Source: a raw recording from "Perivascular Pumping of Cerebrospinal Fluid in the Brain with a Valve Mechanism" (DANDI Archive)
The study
The authors image penetrating branches of the middle cerebral artery in living mice at two depths (0 and 100 µm), with air puffs to the whiskers, to study functional hyperemia (the blood-flow response to neural activity). They ask how arterial wall motion relates to cerebrospinal fluid movement along the spaces around these vessels.

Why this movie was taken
It is one of many such recordings, not chosen for what it shows, and may be uneventful. Male C57BL/6JRj mouse 311, 80 days old, recording 4, at 100 µm (from the session name; the stock description says 0 µm). One grayscale panel: FITC dye in the blood makes vessel lumens bright, so their width reports diameter; vessel walls and the fluid around them are not labelled. The round profile near the centre is the penetrating artery in cross-section; other vessels lie around it. Baseline 0-30 s, air puffs 30-60 s, no stimulus 60-89 s (protocol timing). 178 frames, each averaging 57 raw frames (0.5 s), so heartbeat pulsation is not resolved. Contrast is fixed; motion and bleaching are uncorrected; comb-like edges are a scan artefact. Scale not recorded; the picture may be rotated or mirrored.

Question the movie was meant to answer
Does the artery's lumen diameter change across baseline, stimulation and the period afterwards, and if so when and how?

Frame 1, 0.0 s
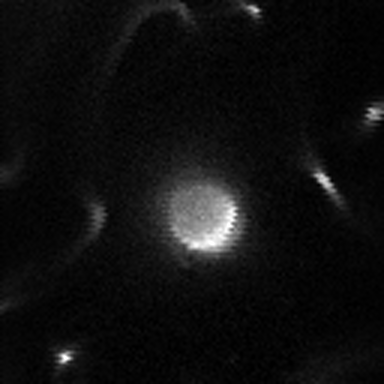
The penetrating artery carries blood from the brain surface down into the cortex and sets how much reaches the capillaries around it. Its wall, unlabelled here, is known to hold an endothelial lining wrapped in ring-like smooth muscle, with a fluid-filled perivascular space and astrocyte endfeet outside. Smooth muscle tone sets the calibre: calcium-driven contraction narrows the lumen, while signals from active neurons and their partners (potassium, nitric oxide, prostanoids), together with endothelial hyperpolarization, relax it. Whisker puffs should test this coupling if the artery feeds responsive cortex, and any wall movement could displace the surrounding fluid.

Now, before any puff, the artery is open and perfused: FITC-plasma fills a nearly round lumen, several times wider than the neighbouring thin vessels, probably capillaries, which appear as short streaks, arcs and spots where they cross the plane. The dye is brightest in a crescent along one side of the lumen. Red cells exclude the dye, so this may be a plasma-rich layer beside a denser red-cell stream, though vessel tilt or light lost through overlying blood could contribute. One frame gives a resting calibre, but cannot show whether tone is steady or already oscillating by vasomotion.

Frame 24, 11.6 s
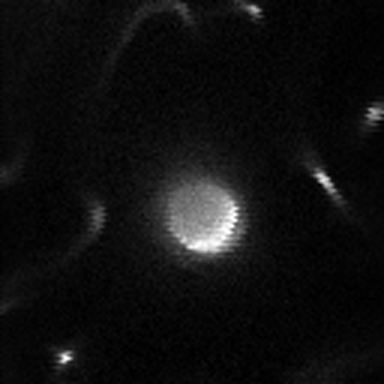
The artery's smooth muscle relaxes slightly and slowly during this stretch of baseline. The lumen is about 3% wider at 11.6 s than at the start, after a gradual rise over several seconds. Its edge has moved outward on every side, both opposite the bright crescent and beyond it, which argues against sideways drift, and the surrounding small vessels stay essentially in place. A small focus shift through a tilted vessel should move one side more than the others, so it explains this less well, although the change is small.

No puffs have been given, so the widening is not a stimulus response. Spontaneous vasomotion, reported in other work at around 0.1 Hz (PMC11023696), or a change in arousal could produce it; one slow swing cannot separate them.

The crescent keeps its place throughout, so it reflects a lasting feature, either stable flow layering or optical geometry, rather than a passing cluster of red cells.

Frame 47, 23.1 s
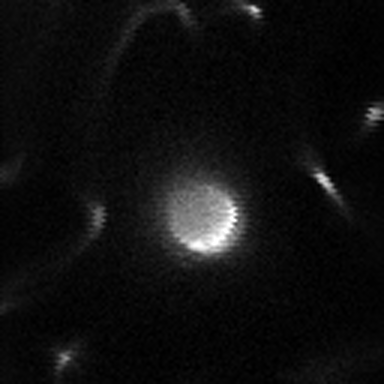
The artery eases back toward its resting calibre late in baseline, so smooth muscle has regained a little tone. The small widening seen at 11.6 s lasted until about 17 s; by 23.1 s the lumen is 1-2% narrower, with the edge drawn in slightly on all sides. A slow rise and fall of about 3% fits weak vasomotion or drifting arousal, and sets the size that a puff response must exceed.

A separate change occurs in one small vessel cut in cross-section away from the artery. From about 17 s it loses more than half of its peak brightness within a few seconds and becomes more diffuse, without moving sideways. The other small vessels change far less: the distant arc and the curved capillary brighten by perhaps 5-10% and the streak dims by about as much. A depth shift large enough to dim one vessel so strongly should have altered more of its neighbours, so red cells, which exclude the dye, probably filled or lodged in that one capillary. A small depth shift could still contribute, especially if that vessel bends at this plane, and its flow cannot be read here.

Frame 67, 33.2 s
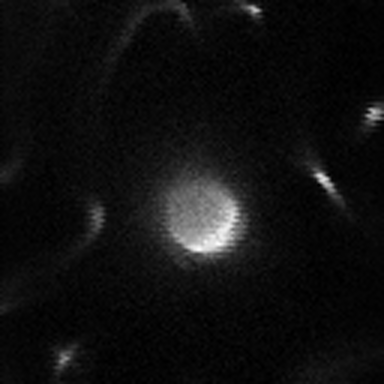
The artery starts to dilate about 3 s after the puffs begin, as its smooth muscle relaxes. From 23 s the lumen first narrows by a further 1-2%, the tail of the slow baseline swing, and it changes by no more than about 1% during the first 2.7 s of stimulation. Between 32.7 and 33.2 s it widens by about 3-5%, with its border moving outward on every side. The neighbouring small vessels show no more than a trace of movement and largely keep their shapes, so neither sideways drift nor a focus change explains this well.

The delay fits other work in mouse cortex, where arteriole dilation follows whisker stimulation within a few seconds, as potassium, nitric oxide and other signals lower smooth muscle calcium. Which of these acts here is not visible.

The crescent is also less sharp and less intense, possibly because faster flow rearranges red cells and plasma, or because the wall moved during averaging. The new width only just exceeds the widest baseline value, but the step takes half a second where the baseline swing took several seconds. It must persist or grow to count as hyperemia.

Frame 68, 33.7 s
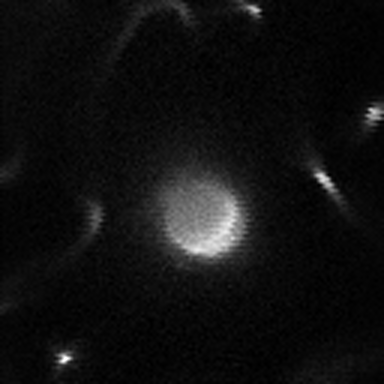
The artery is now clearly dilating, about 3.7 s into the puffs, as its smooth muscle relaxes and arterial pressure pushes the wall outward. Within half a second the lumen widens by a further 5%, reaching roughly 8-11% above its calibre just before the puffs. Its borders move outward on every side, which rules out sideways drift, and the change is now well beyond the baseline swing. In awake mice, arterioles responding to whisker puffs reach an early peak within the first 5 s (PMC9780254).

The curved capillary nearest the artery shifts outward by roughly half the distance the facing wall has moved, while the streak on the other side moves much less. The expanding wall is probably pushing tissue aside; in other work, tissue around penetrating arterioles moved outward by 20-80% of the wall movement (PMC7441569). The same motion may squeeze the unlabelled perivascular space, but the fluid itself cannot be seen.

The small cross-cut capillary that dimmed during baseline regains its full brightness within this same half second. A plug or dense train of red cells may have cleared as inflow rose, though a small depth shift could also restore it; one coincidence cannot show the cause.

The crescent becomes broader and dimmer, probably because its plasma-rich layer is being redistributed or the wall moved during averaging.

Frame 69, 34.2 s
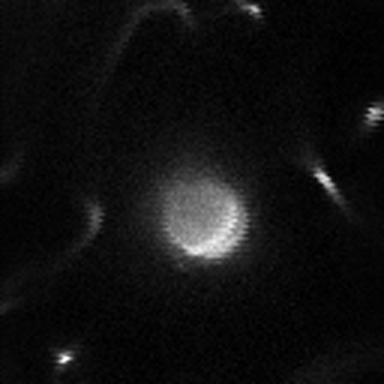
The artery widens a little more, about 4 s into the puffs, so its smooth muscle is still relaxing or has only just reached its most relaxed state. The gain is 2-3%, much less than in the previous half second, which brings the lumen to roughly 10-15% above its calibre just before the puffs. The wall moves outward on both the crescent side and the side facing the curved capillary, by about a pixel-scale step on each, so the growth is not lopsided. Slowing growth suggests that relaxation is approaching the limit set by the wall's stiffness or by the strength of the dilator signal.

The curved capillary stays displaced away from the artery, and the streak on the other side has moved outward by a smaller amount. Outward shifts on opposite sides support the idea that the expanding wall pushes tissue aside, and cannot come from sideways drift of the whole field.

The crescent's bright ridge stays nearly still while a dimmer band widens outside it. The dye-filled plasma has probably followed the receding wall, although wall movement during averaging could also smear the edge.

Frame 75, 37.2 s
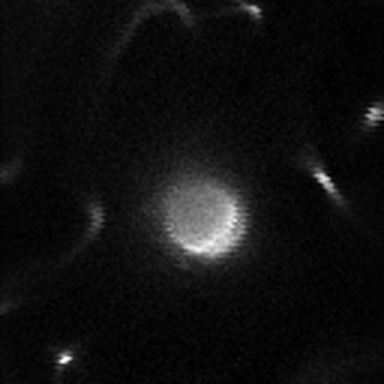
The artery passes its peak and begins to constrict again while the puffs continue, so its smooth muscle is regaining tone. The lumen is widest at about 34.7 s, some 10-14% above its baseline mean, then narrows steadily from about 36 s. By 37.2 s the excess is down to about 5-9%, and the border has drawn inward all around. The decline is smooth over several frames, which a flicker or a brief focus change would not produce.

Arterioles in other work also show an early peak during sustained stimulation. Adaptation of the neural response, fading of the first dilator signals, or a myogenic reaction of the stretched muscle could each bring tone back; none is visible here.

The curved capillary moves back toward the artery as the wall recedes, so the tissue appears to recoil with it. The dimmer dye-filled band outside the crescent's ridge persists but becomes fainter as the lumen narrows, and that favours a link with calibre over simple blur from the earlier outward movement.

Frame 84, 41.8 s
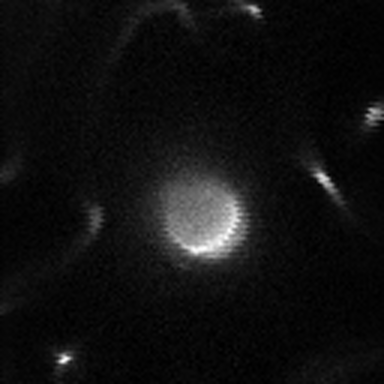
The artery dilates a second time about 11 s into the puffs, after partly recovering, so its smooth muscle has regained some tone and then relaxed again. The narrowing seen at 37.2 s continues until about 39-40 s, when the lumen is still some 4-6% above its baseline mean. From about 41 s it widens quickly, and by 41.8 s it is 8-12% above baseline, with the border moving outward on every side.

A dip and a second rise during steady puffing mean that dilator drive and muscle tone are not in balance. Vasomotion, a change in arousal, or a renewed burst of activity-linked signals could restart relaxation; the recording separates none of these.

The curved capillary, which had returned most of the way, again lies farther from the artery at 41.8 s, while the more distant vessels hardly move. Its position thus follows the artery's calibre through one whole cycle and into the next, strong support for tissue being pushed aside and recoiling. It also dims while displaced, so it may tilt or move slightly in depth.

The crescent's ridge becomes thinner and sharper with its dimmer outer band intact, perhaps reflecting altered plasma layering; flow speed cannot be read from it.

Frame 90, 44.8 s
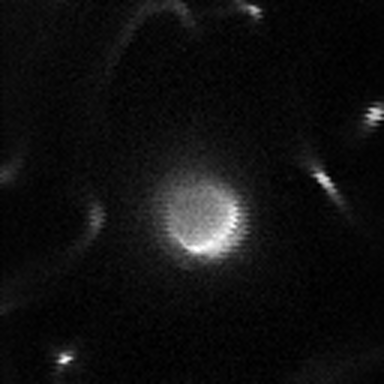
The artery reaches the peak of its second dilation and begins to constrict again, about 13-15 s into the puffs. The lumen is widest at about 42.8 s, 10-15% above its baseline mean and as large as the first peak, then narrows to about 7-9% above baseline by 44.8 s. The border draws inward on all sides, so the muscle is regaining tone as it did after the first peak.

Two peaks of similar height, about 8 s apart, suggest repeated rounds of relaxation and recovery, close to the timescale of vasomotion. Repeated surges of dilator signal or arousal would look the same.

A depth shift is a poor explanation, because the distant vessels do not brighten and dim in step with the two dilations. The curved capillary, however, moves back toward the artery as the wall recedes, as expected of tissue relaxing behind it. The lumen's interior is dimmest when the artery is widest and brightens as it narrows, possibly because a wider column of blood above this plane absorbs more light or because red cells are denser.

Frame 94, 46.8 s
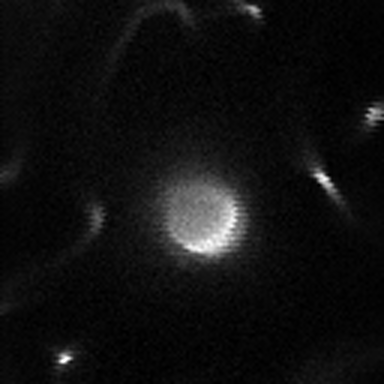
The artery goes on constricting slowly from about 15 to 17 s into the puffs, so its smooth muscle is regaining tone although stimulation continues. The lumen falls from about 7-9% above its baseline mean at 44.8 s to about 5-7% at 46.8 s, a small step that continues the decline from the second peak. Intrinsic, pressure-driven tone is probably outweighing the dilator drive, although neither is measured here. Relaxation after each peak takes only a second or two, whereas the return is several times slower.

The dye-rich side of the lumen changes with calibre. The dimmer band outside the sharp ridge fades as the wall moves inward, and ridge and band merge into one crescent. The curved capillary has also drifted closer to the artery again, while the other small vessels keep their positions, so sideways drift is unlikely.

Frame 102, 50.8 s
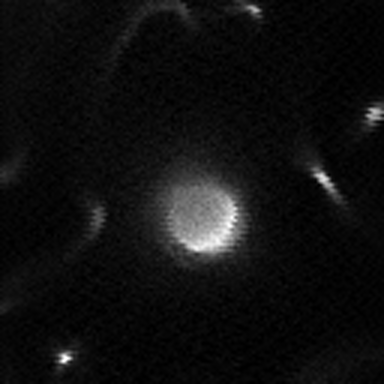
The artery constricts almost to its resting calibre by about 21 s into the puffs, so its smooth muscle has regained nearly all of its tone during continuing stimulation. The lumen narrows gradually from about 5-7% above its baseline mean at 46.8 s to about 2-3% at 50.8 s, close to the widest it became before any puffs. The change between neighbouring frames is within noise, but the slope over these 4 s is consistent and belongs to a decline that began at about 43 s.

Stimulation therefore does not hold the vessel open. Adapting neural responses, loss of dilator signal or the contracting phase of a slow oscillation would each give such a return.

The lumen edge has drawn in on both the crescent side and the side facing the curved capillary, and the band outside the ridge is fainter. The curved capillary has come back almost to its pre-puff place, so the tissue has recoiled with the wall. Small, gradual brightness changes in a few distant vessels may reflect slow depth drift, but they do not follow the artery's rise and fall.

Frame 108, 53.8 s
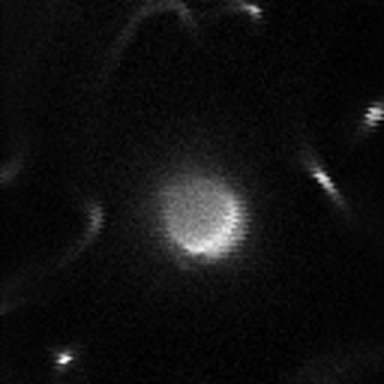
The artery dilates for a third time about 23-24 s into the puffs, as its smooth muscle relaxes again from nearly full resting tone. The lumen changes little until about 52.8 s, when it is only 2-3% above its baseline mean. By 53.8 s it is roughly 5-8% wider than at 50.8 s, with borders moving outward on all sides, so sideways drift cannot explain it.

The second peak came about 11 s earlier, so this could be another cycle of slow vasomotion that stimulation has set going or strengthened. It could also be a late wave of the puff response: in awake mice given 30 s of whisker stimulation, smooth muscle calcium fell at about 2.5 s and again between 20 and 30 s (PMC9780254). Arousal or movement would fit too, and none is recorded here.

The curved capillary is pushed away from the artery once more, by nearly as much as in the earlier dilations. The crescent's ridge dims as its outer band broadens, much as during the first dilation.

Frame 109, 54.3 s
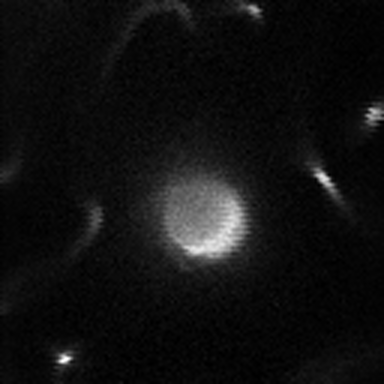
The artery keeps widening over this half second, about 24 s into the puffs, so its smooth muscle is still relaxing. The lumen gains a further 2-3% and now stands about 9-14% above its baseline mean, close to the two earlier peaks. Most of the border moves slightly outward, clearly on the crescent side and only slightly toward the curved capillary. The widening at 53.8 s was therefore the steep part of a real dilation and not a single-frame flicker.

Reaching nearly the same width each time suggests that the muscle relaxes to a similar extent in each episode, perhaps limited by the wall's stiffness.

The dye-filled plasma on the crescent side changes as well. The dimmer outer band brightens until it nearly merges with the ridge, forming one broad crescent. Part of the previous band may have been the wall moving outward during averaging, with plasma now filling that space for the whole frame; shifting red-cell layering could do the same. The curved capillary stays displaced from the artery.

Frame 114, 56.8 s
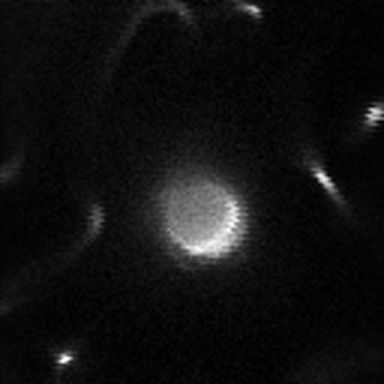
The artery peaks and starts to constrict from about 24 to 27 s into the puffs, so its smooth muscle begins regaining tone before stimulation ends. The lumen is widest at about 54.8 s, 10-15% above its baseline mean and equal to the earlier peaks, and has narrowed to about 8-11% by 56.8 s. Borders on both sides draw inward. As before, the return is slower than the rise, which suggests fast loss of tone followed by gradual recovery of muscle calcium or clearance of dilator signals.

The dye-rich side of the lumen changes with it. The broad crescent separates again, from about 55.8 s, into a thin, sharp ridge with a dimmer band outside it, while the total extent of the dye follows the narrowing. How ridge and band divide is therefore less informative than where the outer band ends, which does track the wall.

The curved capillary moves back toward the artery by about a third of its displacement, fitting recoil of tissue pushed aside at the peak.

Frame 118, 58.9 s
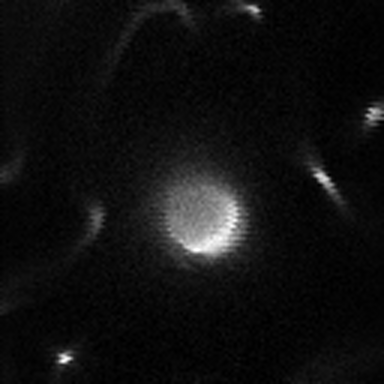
The artery keeps constricting through the last seconds of the puffs, from about 27 to 29 s into stimulation, so its smooth muscle is regaining tone while the stimulus is still on. The lumen falls from about 8-11% above its baseline mean at 56.8 s to about 5-8% at 58.9 s, with the edge drawing inward on all sides. The artery thus enters the post-puff period already well into the return from its third peak, and a fall seen after 60 s need not be caused by the puffs ending.

The crescent's ridge brightens and its outer band fades as the lumen narrows, although the two blend into one zone by 58.9 s. This opposite change of ridge and band has accompanied each return, so it is tied to calibre. Whether red-cell layering, light absorbed by blood above the plane or vessel tilt produces it cannot be told.

The curved capillary lies closer to the artery than at the peak, so tissue recoil continues as the wall recedes.

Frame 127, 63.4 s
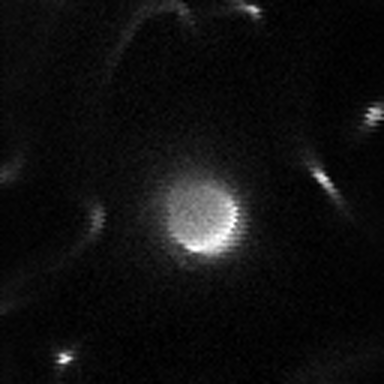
The artery continues to constrict smoothly as the puffs end, so its smooth muscle goes on regaining tone at about the pace it had already set. The lumen is still about 5-6% above its baseline mean at 60 s and about 3-4% above it at 63.4 s. The edge draws inward on both the crescent side and the side facing the curved capillary. There is no step at 60 s, which suggests that the slow return from the third dilation dominates and that removing the stimulus adds little visible change.

A gradual return is expected: vasodilator signals clear and muscle calcium recovers over seconds. Some of the remaining width could reflect lingering dilator influence or arousal, neither of which is measured.

The curved capillary remains only slightly displaced and continues to follow the wall inward. A fine link between the distant arc and its neighbouring spot is brighter than during baseline, but this developed gradually over tens of seconds and probably reflects slow depth drift, so it does not explain the constriction.

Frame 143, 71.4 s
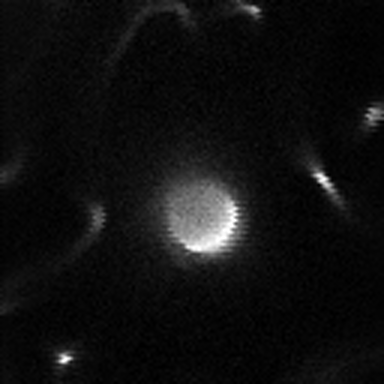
The artery has nearly regained its resting calibre about 11 s after the puffs end, so its smooth muscle has recovered almost all of its tone. The lumen narrows gradually from 63.4 s, is only 1-2% above its baseline mean by about 68 s, and stays there at 71.4 s. That is within the range it covered before any puffs. The outer edge beyond the crescent has drawn in and its dimmer dye band has weakened, as in the earlier returns, while the ridge has regained its baseline brightness.

The slow approach is what would be expected as dilator signals clear and muscle calcium recovers, and no fourth dilation has followed the third even though more time has now passed than between the earlier peaks. If vasomotion was driving the cycles, it has weakened with the stimulus gone.

The curved capillary lies almost at its pre-puff position, so the displaced tissue has largely recoiled. The streak has shifted very slightly and a few distant vessels have become brighter over a long period, signs of slow tissue drift too gradual to cause the dilations.

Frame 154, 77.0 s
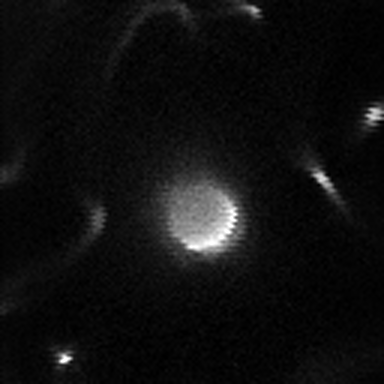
The artery completes its return to resting calibre by about 15 s after the puffs end, so its smooth muscle has regained its baseline tone. The lumen loses the last 1-2% of its excess between 71.4 and about 75 s, and at 77.0 s it matches its baseline mean to within about 1%. The last part of the change comes in over several seconds, consistent with slow recovery of muscle calcium and clearance of dilator signals.

The crescent looks as narrow and bright as it did in baseline, and the lumen's interior has regained its baseline brightness after dimming with each dilation. Bleaching or dye loss therefore cannot account for that dimming; a wider blood column above the plane or altered red-cell filling during dilation could.

The curved capillary stands within a fraction of its former displacement from its pre-puff place, so the tissue has recoiled. The streak has crept slightly over the last tens of seconds, a slow drift unlike the quick, reversible movement around the artery.

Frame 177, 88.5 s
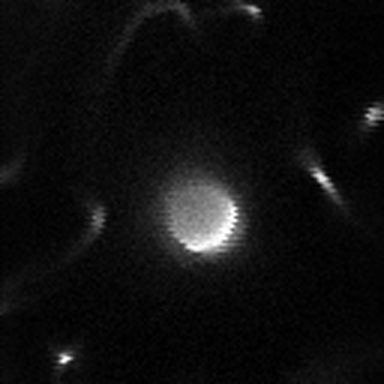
The artery holds its resting calibre from about 17 to 28.5 s after the puffs end, so its smooth muscle tone is steady. The lumen stays within about 1% of its baseline mean throughout, and the interior, the crescent and its outer band change very little. Neither a further constriction below baseline nor a renewed dilation appears in this period.

The quiet contrasts with the stimulation period, when three dilations of 10-15% followed one another within about 20 s. Had a strong rhythm been running independently of the puffs, it should have shown itself here or before 30 s, when the calibre drifted by only about 3%. Stimulation, or arousal that came with it, therefore probably triggered or strengthened the cycles, although one recording cannot separate these.

The curved capillary stays close to its pre-puff place, so the tissue remains recoiled. A very slow creep of the streak indicates slight drift that leaves the calibre unaffected.

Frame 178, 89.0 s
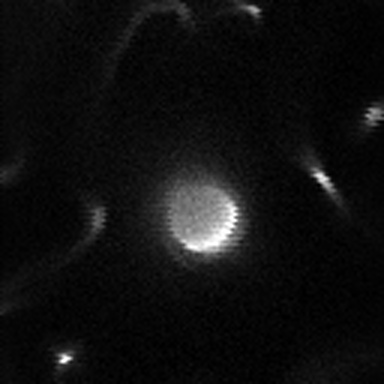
The artery ends the recording at its resting calibre, 29 s after the puffs, with no change in tone over this last half second. The lumen lies within about 1% of its baseline mean, and its edges beside the crescent and facing the curved capillary hold their places. The slight inward look of the border toward the distant arc is no larger than the flicker between frames, so it does not indicate constriction.

Smooth muscle tone has therefore fully recovered, and has been steady for the last 14 s or so. The movie supports a puff-period response that begins about 3 s after onset, repeats twice more during stimulation and is over about 15 s after it ends. Since arousal and movement were not recorded, how much of the response comes from whisker-driven neurons alone stays open.

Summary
Smooth muscle in a penetrating artery sets how much blood reaches the cortex below. Neural activity is known to relax it, and pressure then widens the lumen. Here the FITC-filled lumen drifted by only about 3% during baseline, rising to about 12-17 s and falling back. During the puffs it dilated three separate times, peaking at about 34.7, 42.8 and 54.8 s. Each peak was 10-15% above the baseline mean; the range reflects where the blurred edge is drawn.

Each rise took only a second or two and each fall was slower. Between the first two peaks the artery stayed 4-6% wide; before the third it was within 2-3% of rest. It was already constricting when the puffs ended, was near rest by about 68 s, at rest by about 75 s and steady until 89 s. Smooth muscle probably relaxed and regained tone repeatedly; the signals responsible were not visible.

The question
Yes. The lumen changes little in baseline, begins to dilate about 3 s into the puffs (33.2 s), shows three transient dilations instead of one plateau, and returns to rest about 15 s after the puffs. The edge moves outward on all sides, and distant vessels do not change in step, so neither sideways drift nor a depth shift explains it. Other recordings agree on the start: the same artery at this depth, the same mouse at the upper plane and a second mouse all dilated about 3 s after puff onset, then had further peaks at varying times. The first dilation therefore fits functional hyperemia well. The later ones are less certain in cause, because arousal and movement are not recorded and no recording without puffs was compared.

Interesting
1. The nearest curved capillary moves away from the artery with each dilation and returns with each constriction, by about half the movement of the facing wall. In other work tissue moves outward by 20-80% of wall movement (PMC7441569). The expanding artery probably displaces tissue as well as perivascular fluid. The shift recurs in a second recording of this artery. Confidence is high for the movement, moderate for the mechanical cause. Test by tracking capillaries in depth stacks with the perivascular space labelled.

2. Steady puffing gives repeated dilations, 8 and 12 s apart. Vasomotion triggered or strengthened by the stimulus, bouts of arousal, or a late phase of the response could explain them; smooth muscle calcium falls both early and at 20-30 s of whisker stimulation in awake mice (PMC9780254). Confidence is high for the pattern, low for cause. Test with repeated trials, no-puff controls, pupil and locomotion recording, and smooth muscle calcium imaging.

3. One small capillary away from the artery loses more than half its peak brightness at about 17 s and regains it within half a second at 33.7 s, as the artery first dilates. Red cells may have filled or stalled in it and been cleared as inflow rose; brief capillary stalls are known in mouse cortex (PMC10495839). A small depth shift could contribute, since some neighbours also changed slightly. Confidence is high for the change, low for cause. Test with fast line scans and labelled red cells.

